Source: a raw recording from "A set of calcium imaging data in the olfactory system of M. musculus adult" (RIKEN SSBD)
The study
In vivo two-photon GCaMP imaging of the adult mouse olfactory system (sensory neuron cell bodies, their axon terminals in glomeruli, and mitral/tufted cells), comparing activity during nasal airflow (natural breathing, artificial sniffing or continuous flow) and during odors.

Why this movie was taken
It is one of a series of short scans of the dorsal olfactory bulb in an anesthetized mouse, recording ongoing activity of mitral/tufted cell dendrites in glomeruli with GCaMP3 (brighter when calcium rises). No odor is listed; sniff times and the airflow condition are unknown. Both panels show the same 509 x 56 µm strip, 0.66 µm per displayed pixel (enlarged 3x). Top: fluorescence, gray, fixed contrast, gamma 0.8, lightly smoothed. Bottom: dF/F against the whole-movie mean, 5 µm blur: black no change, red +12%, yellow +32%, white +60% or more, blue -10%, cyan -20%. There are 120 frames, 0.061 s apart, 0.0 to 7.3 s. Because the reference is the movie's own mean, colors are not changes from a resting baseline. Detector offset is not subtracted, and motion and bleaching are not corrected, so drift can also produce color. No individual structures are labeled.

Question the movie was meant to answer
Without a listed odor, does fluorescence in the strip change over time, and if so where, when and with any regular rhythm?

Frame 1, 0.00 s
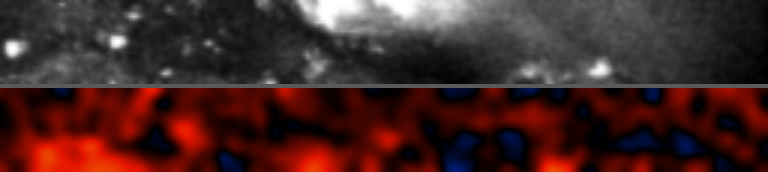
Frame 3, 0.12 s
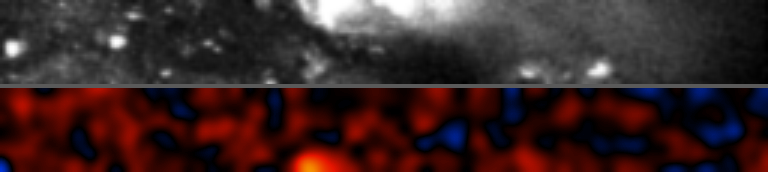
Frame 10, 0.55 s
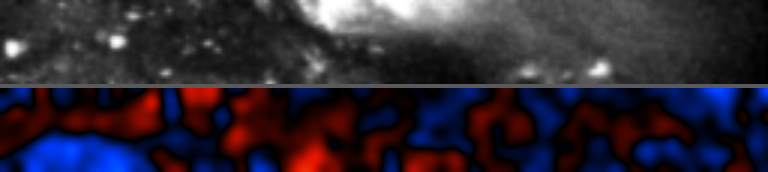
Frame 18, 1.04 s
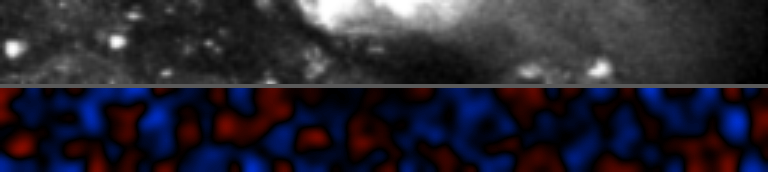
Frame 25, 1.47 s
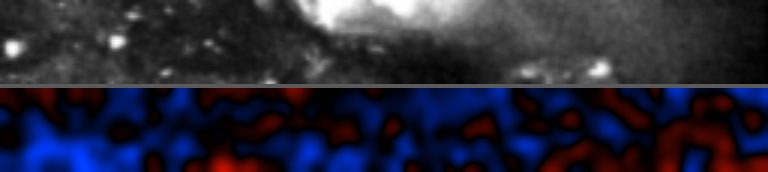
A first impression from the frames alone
One glomerulus-sized patch cycles at about 2.9 per second without a listed odor. Seen: the patch alternates between raised (0.61, 1.66, 2.39, 4.78, 6.50 s) and low (0.55, 2.88, 3.62, 6.01, 7.05 s) inside a similar border. The notes count 19 cycles from 0.61 to 7.18 s. It is high at 2.39 and 6.50 s while most of the strip is slightly low, and low at 3.62 s while the strip is slightly raised, so shared flicker is not enough. Known: anesthetized breathing falls in this range and bulb output neurons can lock to it without odor. Inference: breath-locked calcium in mitral/tufted dendrites of one glomerulus whose sensory neurons are unusually airflow-sensitive or sense a trace odor. Locality is the notable part, because a common airflow drive might be expected to reach several glomeruli.

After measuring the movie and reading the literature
One patch of smell-brain tissue pulses with breathing-like rhythm
With no smell listed, one small patch in an anesthetized mouse's smell centre brightens and dims about 2.9 times a second, in step with a tiny side-to-side movement of the whole tissue at the same rate, which is most likely breathing.

Not testable here, and said first: there is no breathing trace, no calcium-insensitive marker and no recording without nasal airflow.

What is seen is solid. A dim, sharp-edged area of neuropil at the lower edge of the strip brightens and dims 2.92 times a second throughout, by about 11% in amplitude, against 0.1% in dark tissue and 0.3% in the two bright somata beside it. Seven of 72 tiles carry the rhythm, six of them in or beside the patch; at six control frequencies none passes. The reader's 19 cycles are right.

Could processing make it? The color panel is only a rescaling against the movie's mean; the gray panel shows the same rhythm (r=0.99). Blur can spread an edge but cannot create a rhythm. A single optical plane leaves axial movement open. A possible timing error would change the rate, not the existence, of the rhythm.

The useful new measurement is that the whole tissue also moves, by about 0.04-0.05 µm sideways, at the same rate. This holds in five of five regions, one of them hundreds of µm from the patch, and the patch is phase-locked to it (0.86-0.94, chance level about 0.56). Controls show that the measure finds a known shift and is not fooled by brightness. This movement acts as a stand-in for a breathing trace. It is far too small to cause the brightness change: at most 0.14% predicted. It does cut both ways, because movement in step keeps a focus artefact alive; near-noise somata and small dots argue against that, though one soma ring is just above its noise.

All three other movies show a rhythm of 2.7-2.9 Hz, in 31 of 70, 23 of 64 and 21 of 70 tiles; removing the strip-wide median leaves 34, 14 and 14. Movement at that rate appears in them too, although in movie 17 a 4.19 Hz movement is larger over the whole strip.

I therefore put breath or sniff locking at about 90%. Airflow as the route, pressure versus trace odor, and one glomerulus as the unit are inferred. The claimed locality is true of this strip only, much of which is haze, darkness or a bright mass.

The kind of finding is known. Odor-free sniff-locking was imaged in most sensory glomeruli and in tufted cells of anesthetized mice. Iwata and colleagues, probably this dataset's authors, are cited for airflow-responsive mitral dendrites in 80% of glomeruli. A clean confirmation with nothing new in principle.

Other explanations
Axial movement or focus change, about 5%: raised by my own finding that the tissue moves in step. Not directly testable in one plane. Against: somata stay at 0.3% (one ring 0.57%), three small sharp dots stay below their noise maxima, while a dim patch changes 11%. Lateral movement is excluded as a cause: predicted effect under a third of that observed in all significant tiles of all 4 movies.
Purely intrinsic glomerular bursting, about 2%: would not lock to tissue movement over hundreds of µm.
Heartbeat or vessel pulsation, about 3%: the record says most strips run at about 28 Hz, the header gives 0.061 s; if timing were wrong the rate would be nearer 5 Hz. Heartbeat would also move tissue, so locking does not exclude it; a dim glomerulus-like patch with slow decay argues against.
Detector flicker, display or noise, under 1%: dark tissue lacks it; the strip median has 0.16%.

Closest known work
Nearest opened: PMC7378796 (passages). Same: odor-free sniff-locking imaged by two-photon in anesthetized mice, in 90.2% (100% by phase measure) of sensory-terminal glomeruli, and clearly in tufted cells. Differs: GCaMP6f, sensory terminals and somata rather than mitral/tufted tufts, breathing recorded.
PMC13116878 (passages). Same: glomerulus-specific basal activity partly driven by airflow; cites Iwata 2017. Differs: basal Twitch-2B ratios, mainly awake.
PMC6597857 (passages). Contrast: clean-air responses in 22 of 231 superficial tufted and 0 of 89 mitral cells; artificial inhalation at 0.25 Hz.
PMC3027679, PMC8007577 (abstracts only): airflow and bulb rhythm.
Left as new: nothing of principle; only this particular patch.

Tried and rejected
Global flicker. Lateral motion as cause. Bright spot at x~310: varies, not at this rate. Antiphase surround: near noise, not claimed. Phase differences between patches in movies 17 and 37: not built on, since regions were thresholded after blurring and errors are 6-13 degrees. My earlier use of 0.39-0.70 correlations in movie 17 as proof of common drive is dropped: they include shared slow changes. Pairwise phase locking replaced it (medians 0.68, 0.45, 0.70 for far significant pairs in movies 17, 87, 37, against 0.51, 0.37, 0.50 with non-significant tiles); modest, weakest in 87. Two failed scripts rerun (11, 12).

